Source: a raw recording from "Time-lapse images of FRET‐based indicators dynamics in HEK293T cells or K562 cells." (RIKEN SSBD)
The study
Clustered protocadherins are cell-surface adhesion proteins involved in neuronal self-recognition. The collection uses FRET to test protocadherin binding between cells, comparing original with optimized linkers and matched with mismatched protocadherin pairs.

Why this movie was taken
It is one of several recordings of the matched γB2 pair with original (pre-optimization) linkers. Two separately transfected live HEK293T populations were mixed and imaged 24 h later: one expresses mouse γB2 with the donor mTurquoise2 in EC1, the other γB2 with the acceptor Venus in EC5; both lack the intracellular domain. Top, cyan: donor (405 nm excitation). Bottom, yellow: acceptor excited directly at 515 nm, not a FRET channel. Both panels show the same 27.6 x 7.2 µm field at a cell-cell contact, in a single confocal plane (60x). There are 60 frames, about 1.03 s apart (0 to 60.8 s). Between frames 10 (9.2 s) and 11 (10.3 s), a brief full-power 515 nm pulse was aimed at an undrawn 2.8 µm circle, about 80% from the left and 62% from the top of each panel, to bleach Venus. Donor brightening there would indicate FRET. Images are lightly smoothed and enlarged, with fixed contrast per channel and no drift or fading correction.

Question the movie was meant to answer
Does donor brightness in the targeted circle change after the pulse, and how do both channels behave there and elsewhere over the minute?

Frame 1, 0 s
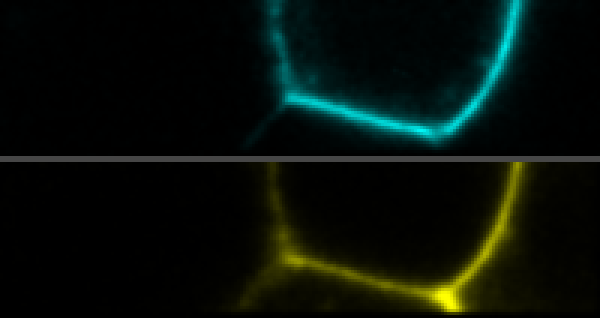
This is a contact between living HEK293T cells joined by γB2 protocadherin. In other work, protocadherins on apposed membranes bind in trans as antiparallel dimers through EC1–EC4, while cis contacts near the membrane help link them into arrays. That antiparallel fit should bring EC1 of one molecule close to EC5 of its partner, so bound mTurquoise2 could pass energy to Venus and be dimmed. Destroying Venus should then brighten the donor. Without their intracellular domains, these proteins report mainly extracellular adhesion.

Before the pulse, a donor cell, only partly in view, carries mTurquoise2-γB2 along its membrane, with little inside. Venus-γB2 from its neighbours follows the same border, strongly along the lower and right sides and more weakly on the left, consistent with γB2 gathered on both faces of the junction. Overlap at this resolution cannot prove binding. At the lower right vertex Venus is brightest and continues beyond the donor border, where donor is scarce; this is probably a junction between two acceptor cells. The faint Venus haze outside the right and lower borders probably comes from inside those neighbours. The pulse will target the right-hand contact, where both partners are present, leaving the lower contact as an unbleached comparison.

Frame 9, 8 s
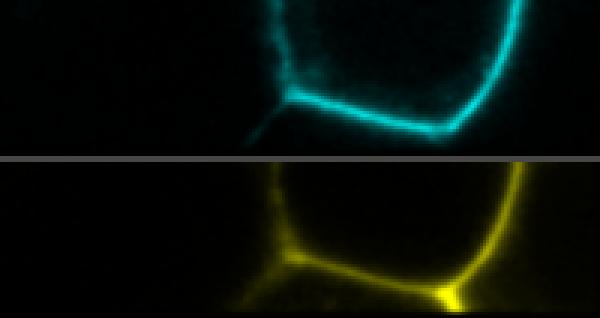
The junction holds steady through the pre-pulse baseline: mTurquoise2-γB2 and Venus-γB2 keep nearly the same brightness and distribution along the right-hand and lower contacts, with no clear fading or sustained local brightening. Routine imaging is therefore not visibly destroying either fluorophore, and any balance of bound and free γB2 appears stable on this timescale. A steady signal cannot show whether individual molecules are exchanging, nor whether energy is passing from donor to acceptor.

The lower border sits a fraction of a micrometre closer to the donor cell's interior, and both markers shift with it. The two membranes thus remain together at this resolution, although slight cell movement and stage drift cannot be separated here. Small changes in donor along the lower contact come and go, so they are not evidence of binding or release. This gives a useful reference: after the pulse, a FRET response should be a donor rise confined to where Venus is lost, exceeding these fluctuations.

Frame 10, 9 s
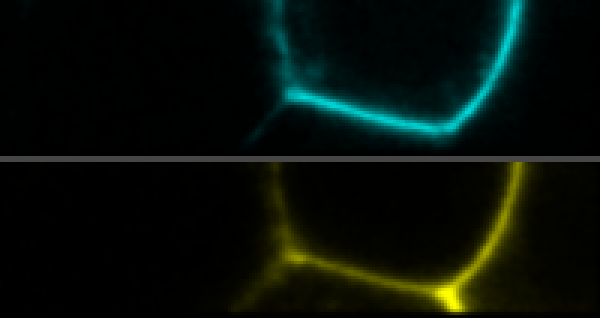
The γB2 junction does not visibly change in this last frame before the pulse. mTurquoise2-γB2 and Venus-γB2 keep their distribution along the right-hand and lower contacts, and the small donor differences along the lower border are no larger than the earlier flicker. Any FRET-related dimming of the donor is therefore already built into this baseline, and only removing Venus can expose it.

A faint mTurquoise2 line also persists beyond the lower left vertex, alongside weak Venus. It is probably a thin donor-cell protrusion squeezed between neighbours, though donor protein on another cell is possible. It lies well away from the target, so it should not affect the test on the right-hand contact.

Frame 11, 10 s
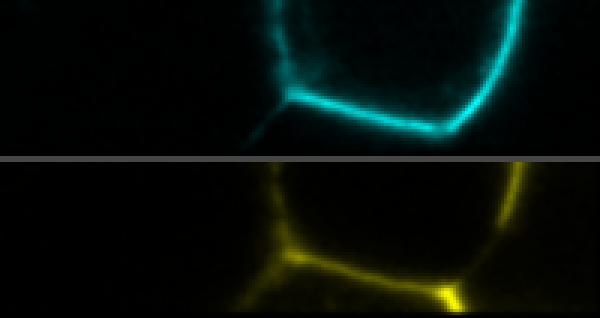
The pulse destroys most Venus fluorescence along about 3 µm of the lower right-hand contact, and mTurquoise2-γB2 brightens there at once. In the targeted circle Venus falls to about 16% of its earlier level while the donor rises about 15%, some fifteen times its frame-to-frame scatter. The rise covers the stretch that lost Venus and is absent along the lower contact and higher up the right-hand contact, as expected if Venus had been drawing energy from mTurquoise2. This reads as FRET: roughly 13% of the donor's excitation was probably passing to acceptors, averaged over bound and unbound γB2.

Light aimed at Venus can itself brighten some cyan proteins by 10–15% (PMC3072413), so the step alone does not prove transfer. A cyan product of bleached Venus is less likely, because donor-poor places that lose Venus gain little donor signal.

The unbroken donor border shows that the junction survives, so the bleached γB2 is probably still in place but dark. Venus haze beside the gap also dims, either inside the neighbour or from out-of-focus membrane. The lower contact and most of the vertex keep their Venus.

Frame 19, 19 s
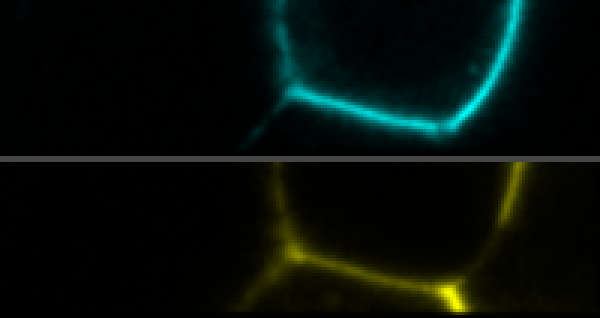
Venus-γB2 barely refills the bleached stretch over these nine seconds. Its signal regains only two or three per cent of the original level, almost all in the first few seconds, and the gap's upper edge stays fairly sharp. Freely diffusing membrane proteins would usually blur such an edge within seconds, so this strengthens the case that most γB2 here is held in place, probably by trans binding and cis-linked arrays. Because it lacks the intracellular domain, anchoring through that domain cannot explain the hold. In other work the related γB4, also without its intracellular domain, forms ordered arrays between HEK293 cells (PMC11830823).

mTurquoise2-γB2 holds its gain through the gap, about 15–16% above the pre-pulse level, while the lower contact stays at its baseline. A lasting step without a slow climb is what relief from energy transfer should leave while Venus remains dark. It is not a passing flicker, although a direct effect of the pulse on the donor could also last this long.

A small donor spot just inside the right-hand membrane is probably a vesicle carrying γB2, but its direction of travel is unclear.

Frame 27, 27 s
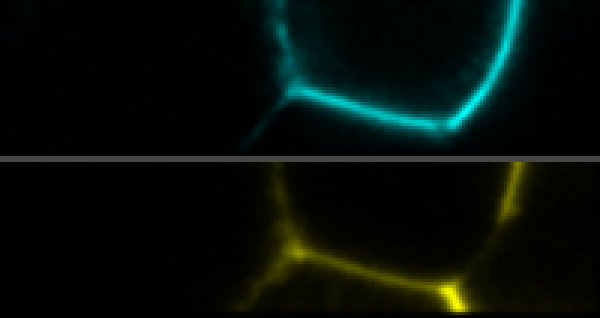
Venus-γB2 still has not refilled the bleached stretch about 17 s after the pulse: only the faint trace remains between the upper segment and the vertex, and the boundary has not spread into the gap. The longer wait strengthens the case for γB2 held in the junction, although a slow exchange over minutes would look the same so far.

From about 21 s, a small Venus bump persists at the lower end of the surviving segment, on the acceptor neighbour's side. It is probably a vesicle close to the membrane or a small membrane fold in that cell; it does not advance into the gap, so it is not refilling the contact.

mTurquoise2-γB2 stays about 16–17% brighter along the bleached stretch than before the pulse, while the lower contact stays near its baseline. With the acceptor neither returning nor fading further there, the donor's steadiness fits a one-time release from energy transfer. The donor spot inside the right-hand membrane fades from view, probably because the vesicle left the focal plane.

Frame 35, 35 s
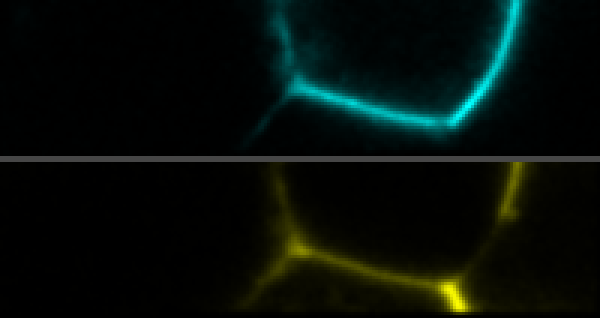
Venus-γB2 still does not refill the bleached stretch about 25 s after the pulse. The surviving upper segment, its small bump and the bright vertex all keep their places along the contact, so unbleached protein on both sides remains confined. This continues to favour γB2 being held in the junction. Venus on the unbleached lower contact has meanwhile faded by about 15–20% since the start, probably from repeated imaging.

mTurquoise2-γB2 is now about 18% above its pre-pulse level along the bleached stretch, while the lower contact is slightly below its own baseline. Before the pulse this stretch was the dimmer of the two; now it is the brighter. A fixed difference in donor density or membrane tilt cannot explain that reversal, which supports release from energy transfer. The few per cent gained since the pulse arrive without further Venus loss in the gap, so they more likely reflect slight movement, focus or donor redistribution than more FRET release.

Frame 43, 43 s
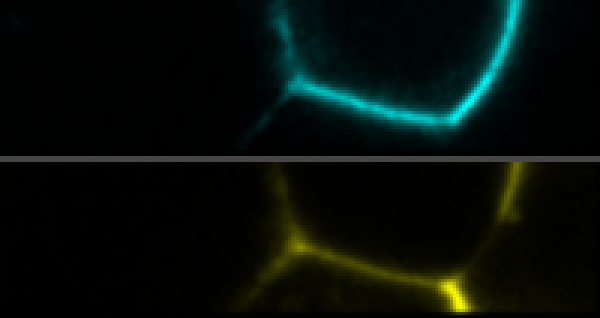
The γB2 junction is essentially unchanged 33 s after the pulse. Venus-γB2 still leaves the bleached stretch nearly dark, while the upper segment and the vertex keep their places. The two reservoirs flanking a gap of only a few micrometres have not spread into it, so slow exchange or trapping of γB2 remains the best reading. The small bump on the acceptor neighbour's side varies in brightness but stays at the end of the surviving segment, so it is not delivering visible Venus-γB2 to the gap.

mTurquoise2-γB2 stays about 20% above its pre-pulse level along the bleached stretch, most of that gained in the single step at the pulse. The donor is also bright higher up the right-hand contact, but there it was already bright before the pulse and has not changed. Judged against its own baseline, each part of the border therefore agrees: the donor gained where Venus was destroyed and not where Venus survives. That match in place supports FRET release more strongly than comparing absolute brightness between contacts.

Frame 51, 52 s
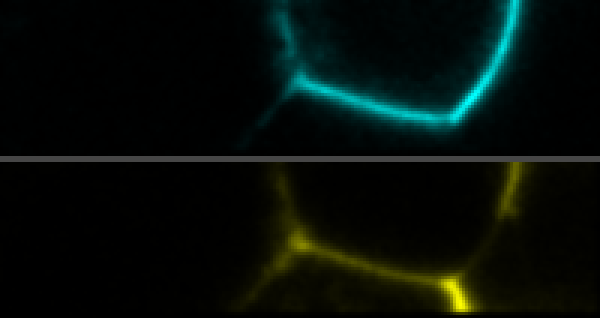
The γB2 junction stays in the same bleached state about 42 s after the pulse. Venus-γB2 still shows only the faint trace between the upper segment and the vertex, with no visible spread from either reservoir, so the protein in this contact is exchanging slowly at most. mTurquoise2-γB2 also holds its gain along the bleached stretch, about 20% above its pre-pulse level, as expected while the acceptor there remains dark.

The lower contact, both vertices and the edge of the gap all move about 0.1 µm toward the donor cell's interior during this interval. Such a shared shift is what drift of the field would give, and movement of the whole group of cells would look the same, so it is not evidence of a local push or pull. Both markers move together and the membranes stay joined at this resolution.

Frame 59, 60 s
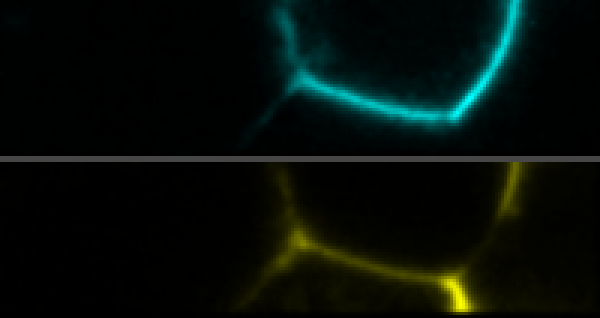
The γB2 junction ends the minute much as the pulse left it. About 50 s after bleaching, Venus-γB2 still leaves only a faint trace between the upper segment and the vertex, near 15% of its earlier level, so protein from the bright reservoirs on either side has barely entered the gap. Slow exchange in a bound, cis-linked array remains the likeliest explanation. However, the pulse tested only acceptor mobility, and without a bleached non-contact membrane, trans binding cannot be singled out as the cause.

mTurquoise2-γB2 stays about 20% above its pre-pulse level along the bleached stretch, of which about 15% came in the single step at the pulse, while the lower contact has slipped a few per cent. Uneven donor density cannot produce that step, because the same membrane is compared with itself. For this pair with the original linkers, the movie therefore shows a stable junction, clear local acceptor loss and a modest, lasting donor gain best explained by FRET between γB2 molecules across the contact. The transfer is modest perhaps because many donors are unbound, or because the fluorophores sit far apart or are poorly oriented.

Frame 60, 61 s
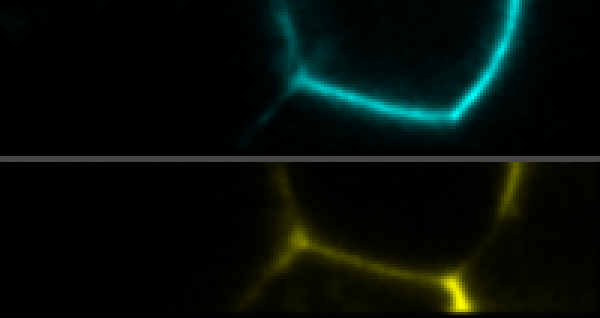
The γB2 junction does not visibly change in this last second. Venus-γB2 still leaves only the faint trace across the bleached stretch, about 51 s after the pulse, while the upper segment and the bright vertex keep their places. mTurquoise2-γB2 remains continuous there and about 18% brighter than before the pulse, and its small differences from the previous frame are no larger than the usual flicker.

The system therefore ends in a steady state: the membranes stay together, and the bleached acceptor is probably still in place but dark, exchanging too slowly to be replaced within a minute. This fits γB2 held in the contact by trans and cis binding, without proving it. The donor has kept the gain it made at the pulse, which supports FRET over a passing fluctuation; a donor-only or mismatched contact would still be needed to rule out a direct effect of the pulse on mTurquoise2.

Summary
ΓB2 on neighbouring HEK293T cells can bind in trans through its extracellular domains, and in other work cis contacts are thought to link such dimers into arrays (PMC5106212). Here a donor cell carries mTurquoise2-γB2 along its border, with Venus-γB2 on the neighbours' side. Both stay aligned and nearly steady from 0 to 9.2 s. Between 9.2 and 10.3 s the pulse destroys most Venus in roughly 3 µm of the right-hand contact, beside the lower right vertex, and dims nearby Venus haze. In the same frame mTurquoise2-γB2 brightens along that stretch by about 15%. Through 61 s the gap keeps about the same length and barely refills, so Venus-γB2 exchanges slowly at most. A small Venus bump appears beside the gap's upper edge at about 21 s.

Across the minute the lower contact moves about 0.6–0.9 µm toward the donor cell's interior. The gap and both vertices share about 0.5–0.6 µm of this, so field drift could explain most of it. The left vertex moves 0.2–0.3 µm farther and the left membrane draws inward, so the left side of the cell probably also changes shape.

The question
Answered for this contact: yes, the donor changes. Venus in the targeted circle drops to about 16% by 10.3 s, and along the bleached membrane it stays near 15% to the end. Donor brightness there rises about 15% in one frame, against a scatter of about 1%, and holds at 15–20% above baseline. The lower contact and the unbleached upper right-hand contact show no such step. The bleached stretch was dimmer than the lower contact before the pulse and is brighter after it, which fixed donor density or membrane angle cannot explain. Elsewhere, Venus on the unbleached contacts falls about 10–15% at the pulse and is about 25% below its starting level by the end, while the donor changes by only a few per cent.

The simplest reading is FRET between matched γB2 molecules, with an apparent efficiency near 13%. Three other recordings of this pair with original linkers show steps of about 8–20%, and two with optimized linkers about 50%, so the original linkers report binding but weakly. Light used to bleach yellow proteins can brighten some cyan proteins by 10–15% without FRET (PMC3072413), so a donor-only or mismatched contact is needed to be certain.

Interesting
1. *Slow Venus-γB2 exchange without its intracellular domain.* Cis and trans binding may trap γB2 in the contact; the related γB4 without its intracellular domain forms ordered arrays between HEK293 cells (PMC11830823). I am confident that recovery is slow over 51 s, but unsure why. Compare recovery at contacts and free membrane, using mutants that block trans or cis binding, and follow for longer.

2. *Venus brightest at the vertex, where donor is scarce.* Two acceptor cells may meet there, each adding γB2, or membrane may fold there. The enrichment is clear; its cause is uncertain. A z-stack with a separate membrane dye and differently tagged acceptor cells would separate membrane amount from γB2 density.

3. *A thin donor line beyond the lower left vertex, between neighbours, all minute.* It is probably a donor-cell protrusion held between them, but might be donor protein transferred to another cell. I am moderately sure it is a protrusion. Volume imaging with a cytoplasmic marker in donor cells would test continuity.

